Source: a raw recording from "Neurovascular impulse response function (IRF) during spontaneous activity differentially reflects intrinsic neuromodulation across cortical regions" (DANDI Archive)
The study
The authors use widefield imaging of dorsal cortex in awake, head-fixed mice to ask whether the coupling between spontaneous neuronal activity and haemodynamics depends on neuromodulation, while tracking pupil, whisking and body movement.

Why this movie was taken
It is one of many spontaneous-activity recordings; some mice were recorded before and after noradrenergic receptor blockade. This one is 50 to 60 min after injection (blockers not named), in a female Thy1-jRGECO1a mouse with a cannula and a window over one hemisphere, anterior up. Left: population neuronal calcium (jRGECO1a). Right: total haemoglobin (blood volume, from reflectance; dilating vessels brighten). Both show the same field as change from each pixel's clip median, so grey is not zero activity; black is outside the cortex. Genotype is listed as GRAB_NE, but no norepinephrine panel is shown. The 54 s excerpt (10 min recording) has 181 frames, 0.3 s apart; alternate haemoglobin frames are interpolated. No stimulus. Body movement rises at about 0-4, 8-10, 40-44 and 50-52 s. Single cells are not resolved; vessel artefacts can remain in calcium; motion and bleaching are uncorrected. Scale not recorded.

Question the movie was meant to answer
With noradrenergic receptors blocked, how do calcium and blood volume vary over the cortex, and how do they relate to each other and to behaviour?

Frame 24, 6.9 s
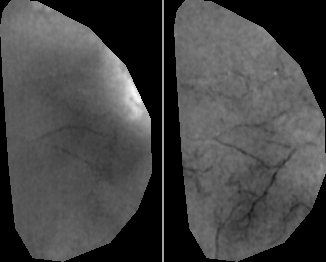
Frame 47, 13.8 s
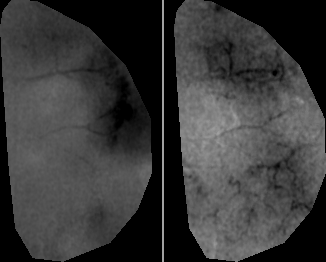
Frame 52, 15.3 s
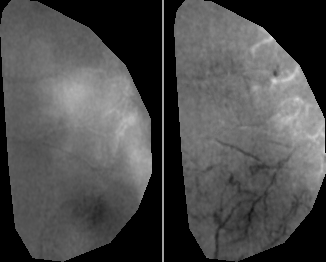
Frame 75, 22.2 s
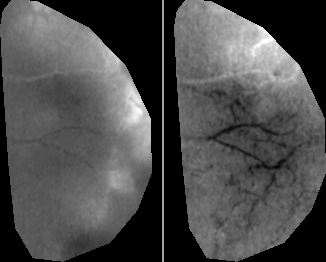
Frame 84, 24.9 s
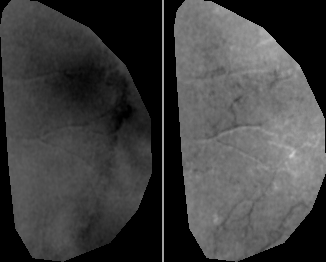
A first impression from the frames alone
Medial blood volume drops for about a second at the start of medial neuronal recruitment in every movement bout. Seen: medial tissue and midline-converging vessels lost haemoglobin at 1.8, 9.6, 42.0 and 50.4 s, once per listed bout, then recovered within about a second, before medial arterioles dilated. Known: large draining veins show an early haemoglobin fall in running mice (PMC11931294), and locomotion raises intracranial pressure (PMC8802326). Inference: veins may be emptied mechanically or make room for arteriolar filling, and this may not need adrenergic receptors. Tissue displacement is clear at 42.0 and 50.4 s and could supply much of the signal. Alternate haemoglobin frames are interpolated, so real sampling is about 0.6 s.

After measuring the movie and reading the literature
Surface brain veins briefly empty as mice move
In all four movement bouts of one mouse given noradrenaline-receptor blockers, the large veins on the cortical surface lost blood volume for about a second, far more than arteries did; why is not tested here, and a similar vein response was already published.

The cause cannot be tested here: no pressure, vein diameter, focus or raw reflectance is available, and the pre-injection clip has no isolated movements. What can be tested is whether veins lose blood volume when the mouse moves.

They do in 4 of 4 movement bouts in this clip, from one mouse. Cortical blood volume usually rises seconds after movement as arterioles dilate; here a faster fall comes first. Subtracting neighbouring real samples leaves the same midline-converging vein tree dark each time. My first vein masks came from the dips themselves, so I repeated the test with a mask from another recording. Veins still fell 0.46 to 0.69 uM relative to flanks, the four lowest of 89 samples, with -0.24 the lowest elsewhere.

Tissue movement is the obvious suspect and is correlated with the measure outside the dips (r 0.53). But simulated shifts and blurs change it by at most 0.035 uM, and the dips remain the four lowest after displacement is regressed out. Excerpting and interpolation cannot create them, since all lie on real samples. The neighbour subtraction does favour one-sample events: against preceding samples only, the dips rank 8, 1, 3 and 5 of 88. A brightness or depth change could still explain part, particularly the tissue component.

Three parts of the first description need narrowing. The tissue fall is not strictly medial. It falls on the rise or peak of calcium, not its start. Arteries fall much less than veins but medial arteries are not flat (z -0.2 to -1.7).

Replication is limited. In the same mouse's next recording the strong bout has a clean vein map at 17.4 s, before the largest displacement, and the weak bout a smaller match. In two other mice one of two bouts each holds the clip's lowest vein value, but with paired edges, and the other bout shows nothing. A third mouse cannot be tested. Sampling at 0.6 s could miss so short an event.

Passive squeezing of veins by movement-linked pressure is the likeliest cause, by inference: published work reports pressure rising before locomotion and with small movements (PMC8802326). The venous fall itself is known: PMC11931294 describes it in draining veins over 2343 locomotion events and proposes pressure or space-saving, without neural recording. New here are simultaneous calcium, a hemisphere-wide view and occurrence after noradrenergic blockers. That it does not need adrenergic receptors is consistent with the clip, not shown. The source paper's text was not found; its abstract does not mention the effect. The full 10 Hz recordings, registered and aligned to movement onset before and after injection, would settle it.

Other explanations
1. In-plane displacement alone, about 0.04. For: signed displacement correlates with the vein measure outside dips (r 0.53) and three of four dips lie on the same side of the displacement axis (z -1.2, 0.4, -1.2, -2.2); edges visible at 141 and 169. Against: simulation and regression; the 12 most displaced other frames give -0.24 to +0.39.

2. Axial movement, focus or brightness change, about 0.12. For: coincides with body movement; nearby tissue dims too, widely at 1.8 s; medial arteries fall slightly. Against: simulated blur does not reproduce it. Brightness change cannot be excluded without raw reflectance and could supply much of the tissue component.

3. Optical leakage from fluorescence, under 0.05. Haemoglobin and calcium transients outside dips are uncorrelated (r -0.04 to -0.13). But a large anterior calcium event at 27.0 s did coincide with -0.67 uM anteriorly. Veins brighten in the calcium panel during bouts but this does not track haemoglobin contrast overall (r -0.03), so it is no confirmation.

4. Active venous constriction or brain-driven 'space-making', about 0.08: real but not passive. Nothing here separates it from compression.

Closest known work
PMC11931294 (opened): nearest. Over 2343 spontaneous locomotion events in awake mice, large veins draining to the sagittal sinus show a fast early fall in total haemoglobin before the rise in whisker-barrel vessels; compression by intracranial pressure or 'space-saving' is proposed; no neural recording. Left as new here: simultaneous calcium, several veins across one hemisphere with adjacent tissue, and occurrence after noradrenergic blockers (one mouse).
PMC8802326 (opened): states that intracranial pressure rises before locomotion and can rise with small movements. Supports the mechanism, not the dip.
PMC4181491 (abstract only): most dural vessels constrict in locomotion.
PMC9191662 (abstract only): fast two-photon blood-flow imaging. PMC11931294 mentions a fast two-photon study with sharp vein constrictions; I did not verify which paper.

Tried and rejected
Displacement as the whole signal: rejected by simulation and regression. Circular vein mask: replaced by independent and leave-one-out masks. Interpolation: all dips are on real samples. Calcium cross-talk: no correlation outside dips. Complete arterial sparing: withdrawn, medial arteries fall slightly. Finer timing from vein brightness in the calcium panel: abandoned. Strictly medial localisation and onset timing: not upheld. Clean replication in other mice: not found; 0.6 s sampling may miss it, so this is not evidence of absence. Could not be run: raw-wavelength registration, focus tracking, pressure, vein diameter, alignment to movement onset, isolated pre-injection bouts.

